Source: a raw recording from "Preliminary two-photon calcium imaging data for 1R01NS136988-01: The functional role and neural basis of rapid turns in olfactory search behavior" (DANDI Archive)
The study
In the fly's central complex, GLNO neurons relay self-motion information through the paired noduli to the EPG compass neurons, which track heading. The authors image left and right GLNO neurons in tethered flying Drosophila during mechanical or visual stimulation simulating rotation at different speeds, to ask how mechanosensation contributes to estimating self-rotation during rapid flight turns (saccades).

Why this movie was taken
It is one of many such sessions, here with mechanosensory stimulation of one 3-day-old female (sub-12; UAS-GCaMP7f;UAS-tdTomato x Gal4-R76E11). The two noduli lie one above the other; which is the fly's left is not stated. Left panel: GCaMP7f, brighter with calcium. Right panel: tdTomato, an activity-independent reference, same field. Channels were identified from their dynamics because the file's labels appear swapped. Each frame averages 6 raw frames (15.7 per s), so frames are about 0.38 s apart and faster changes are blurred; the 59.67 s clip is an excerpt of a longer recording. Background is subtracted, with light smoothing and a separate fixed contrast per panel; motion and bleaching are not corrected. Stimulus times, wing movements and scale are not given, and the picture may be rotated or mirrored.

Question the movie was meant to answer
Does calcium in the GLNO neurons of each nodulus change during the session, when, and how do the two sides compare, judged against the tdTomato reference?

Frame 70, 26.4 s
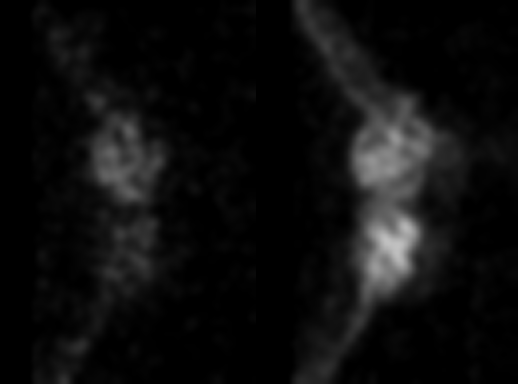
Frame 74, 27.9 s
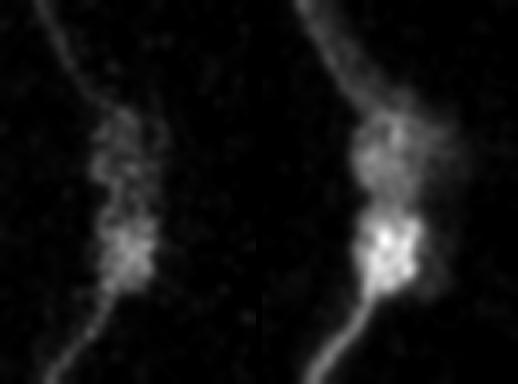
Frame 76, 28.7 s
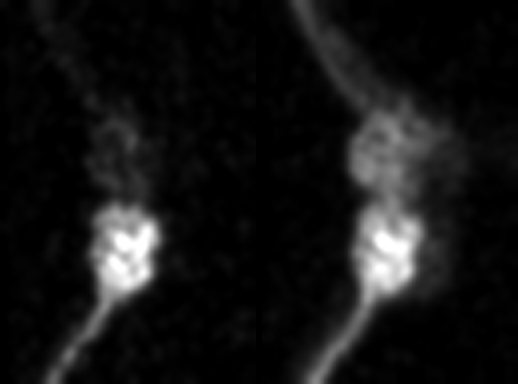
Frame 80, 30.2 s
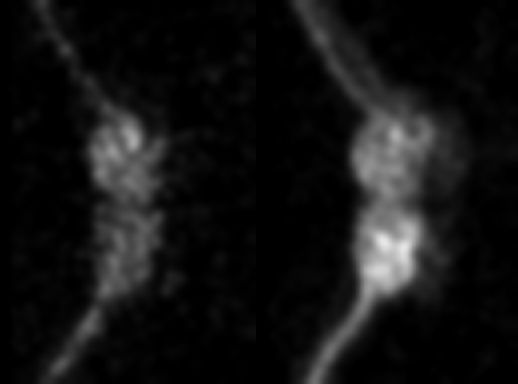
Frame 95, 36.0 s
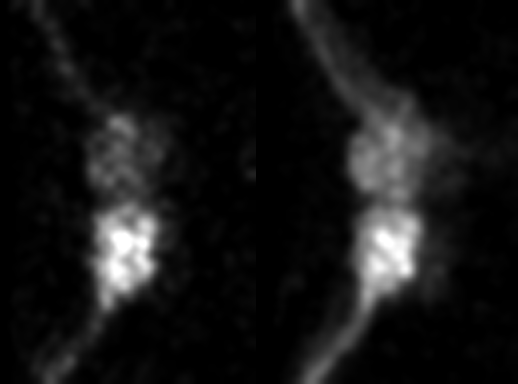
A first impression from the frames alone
The losing arbor drops below its level during quiet balance, suggesting tonic GLNO activity that is modulated both ways. At 31.4 s, with the upper side leading, the lower arbor is dimmer than during the low, nearly equal balance at 32.1-34.8 s, despite similar tdTomato. The upper arbor likewise almost disappears at 11.1, 37.5 and 44.0 s but is visible in balance at 34.0 s. A resting neuron that is only excited by its preferred turn would not fall below balance. Inference: GLNO cells carry tonic activity that is withdrawn or inhibited during the opposite turn, so each side could signal both directions over part of its range.

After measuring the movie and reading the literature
Fly turn-sensing cells dip below balance; cause unresolved
In one flying fruit fly, the turn-signalling nerve endings on the losing side were dimmer than when both sides were dim, but a simple model with no resting activity produces a similar pattern, so the recording does not show that resting activity is being silenced.

GLNO neurons carry self-motion signals into the paired noduli. In this fly the two noduli trade places: as one brightens the other dims (correlation -0.70). The first reader saw the loser dimmer than in a quiet balance and inferred resting activity that the opposite turn withdraws. That inference needs turn direction, true rest, a decay constant or voltage. None is in the file, so the cause is untested.

The dip is there at the named frames. At 31.0-31.7 s, with the upper leading, the lower ratio is 0.055-0.059. It rises to 0.103 at 32.1 s, settles at 0.063-0.078 by 33.3-34.8 s, and falls to 0.051 when the upper surges again. Raw green falls about 22% and tdTomato about 4%. An inner-core region agrees. The upper arbor dips below its balance level in 20 of 21 lower-lead episodes, the lower in only 6 of 9. Averaged over all losing frames, the lower (0.0675) nearly equals this balance level (0.0707) and exceeds a third balance (0.0632). So the lower dip is small and not a firm rule.

The pattern recurs in 8 of 11 testable arbors, in 4 of 5 other movies, and in neither sub-07 arbor. That count cannot decide the mechanism. When I simulated strictly rectified turn signals with no tonic term, 5-11 of 12 arbors passed at decays of 0.5-0.66 s, with a median effect of 0.05-0.06 of range against 0.054 observed.

At the frames in question, the same model with 0.66 s decay accounts for much of 85-88 but is too low by 0.07-0.14 at 89-92. At 0.36 s it fails; at 1.0 s it predicts too much in all six movies. The answer therefore turns on a decay constant that the movie does not fix. Six-frame averaging could also blend turns that alternate within 0.38 s into a false balance.

Evidence for tonic activity: the lower arbor rises as its opponent relents, and 16 of 27 balance episodes have both arbors above the losing 75th percentile. Evidence against: in 11 of 27 they do not, and in three, all sub-07, neither is raised. Whether that fly was at rest is unknown. tdTomato covaries with activity (r 0.70-0.95), so small ratio differences deserve caution.

There is no source paper. P-EN neurons, the target of GLNO, already are known to spike at rest and to fire less for non-preferred turns; locust homologues behave likewise. A 2023 GLNO preprint cited in a check could not be read.

Verdict: the dip at the named frames is real, and tonic two-way signalling is possible (about 25%) but not needed. Full-rate data with wing-stroke and stimulus times, or GLNO voltage, would settle it.

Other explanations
1. Tonic GLNO activity withdrawn or inhibited by the opposite turn (the reader's claim), about 25%. For: the lower arbor steps UP at frame 85 as the upper falls, so that level is not only its own earlier burst; deconvolved input exceeds 0.1 of range on both sides in 47-53% of 15 main balance frames at tau 0.66-0.36 (40% at 1.0), but only 14-33% in the other five movies at those two values; 16 of 27 balance episodes have both arbors above the losing 75th percentile. Falls are faster when the other side rises (fastest-decile tau 0.36 against 0.66 s, n=112 and 373 steps), confounded because complete shut-off coincides with the other side's rise. Against: 11 of 27 episodes do not have both raised, and in 3, all sub-07, neither is, as the reader's refuter would require if that fly was at rest, which is unknown. The no-tonic simulation matches the repeat count.
2. Residual calcium alone, about 5%: can account for much of frames 85-88, not 89-92 unless decay is near 1 s, which then over-predicts balance.
3. Focus, motion or reference artefact, about 5%: main shifts were at most 0.5 raw pixel and raw green falls much more than tdTomato, but tdTomato follows activity.
4. Spill from the bright neighbour: wrong sign, since it would brighten the loser.
Processing: background clipping and smoothing apply alike to losing and balance frames and losing pixels stay above the clip, so they are unlikely to make the dip (inference). Averaging six raw frames CAN turn left-right alternation faster than 0.38 s into an apparent balance, untested here. The excerpt may leave out true rest.
Percentages are judgement.

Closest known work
Nearest: PMC5440168 (Turner-Evans 2017; passages opened). P-EN activity flip-flops between the noduli with turns; single P-ENs 'tend to spike at rest', raise firing for one turn direction and lower it for the other, with sigmoidal tuning. Same: nodulus, opposed sides, two-way modulation. Differs: P-EN (the GLNO target), walking flies, voltage and known behaviour. Left as new: only whether GLNO itself does this in flight, which this movie does not establish.
PMC10175609 (locust; passages opened): CL2 (P-EN-like) neurons rise above and fall below baseline for opposite rotations.
PMC10354172 (bee; passages opened): summarises Stone 2017, noduli-input TN cells excited by one motion direction and inhibited by the other; translation, not rotation.
PMC11703117 (locust model; passages opened): cites Hulse et al. 2023 (bioRxiv) for GLNO carrying rotational velocity to P-EN. That preprint was not found or read and may already report two-way GLNO tuning.
PMC9477501 (connectome; passages opened): GLNO inputs PEN; no activity data in the passages returned.

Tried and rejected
Spill from the bright arbor (wrong sign). Focus/reference artefact as main cause. The losing floor as proof of silence: it resembles unmodulated tdTomato-rich tissue, which may itself hold resting GCaMP or bleed-through. The circular-shift statistic as evidence for tonic activity: the no-tonic simulation gives the same effect. u-l correlation within balance (-0.03 to -0.25, five movies): too weak to choose. Two guessed paper ids: one absent, one unrelated. Corrected from my first draft: the repeat is 4 of 5 opened movies, not 5 of 5; the testable arbors are 11, not 12; and the statement that rectified push-pull mimics the repeat has now been run rather than assumed.

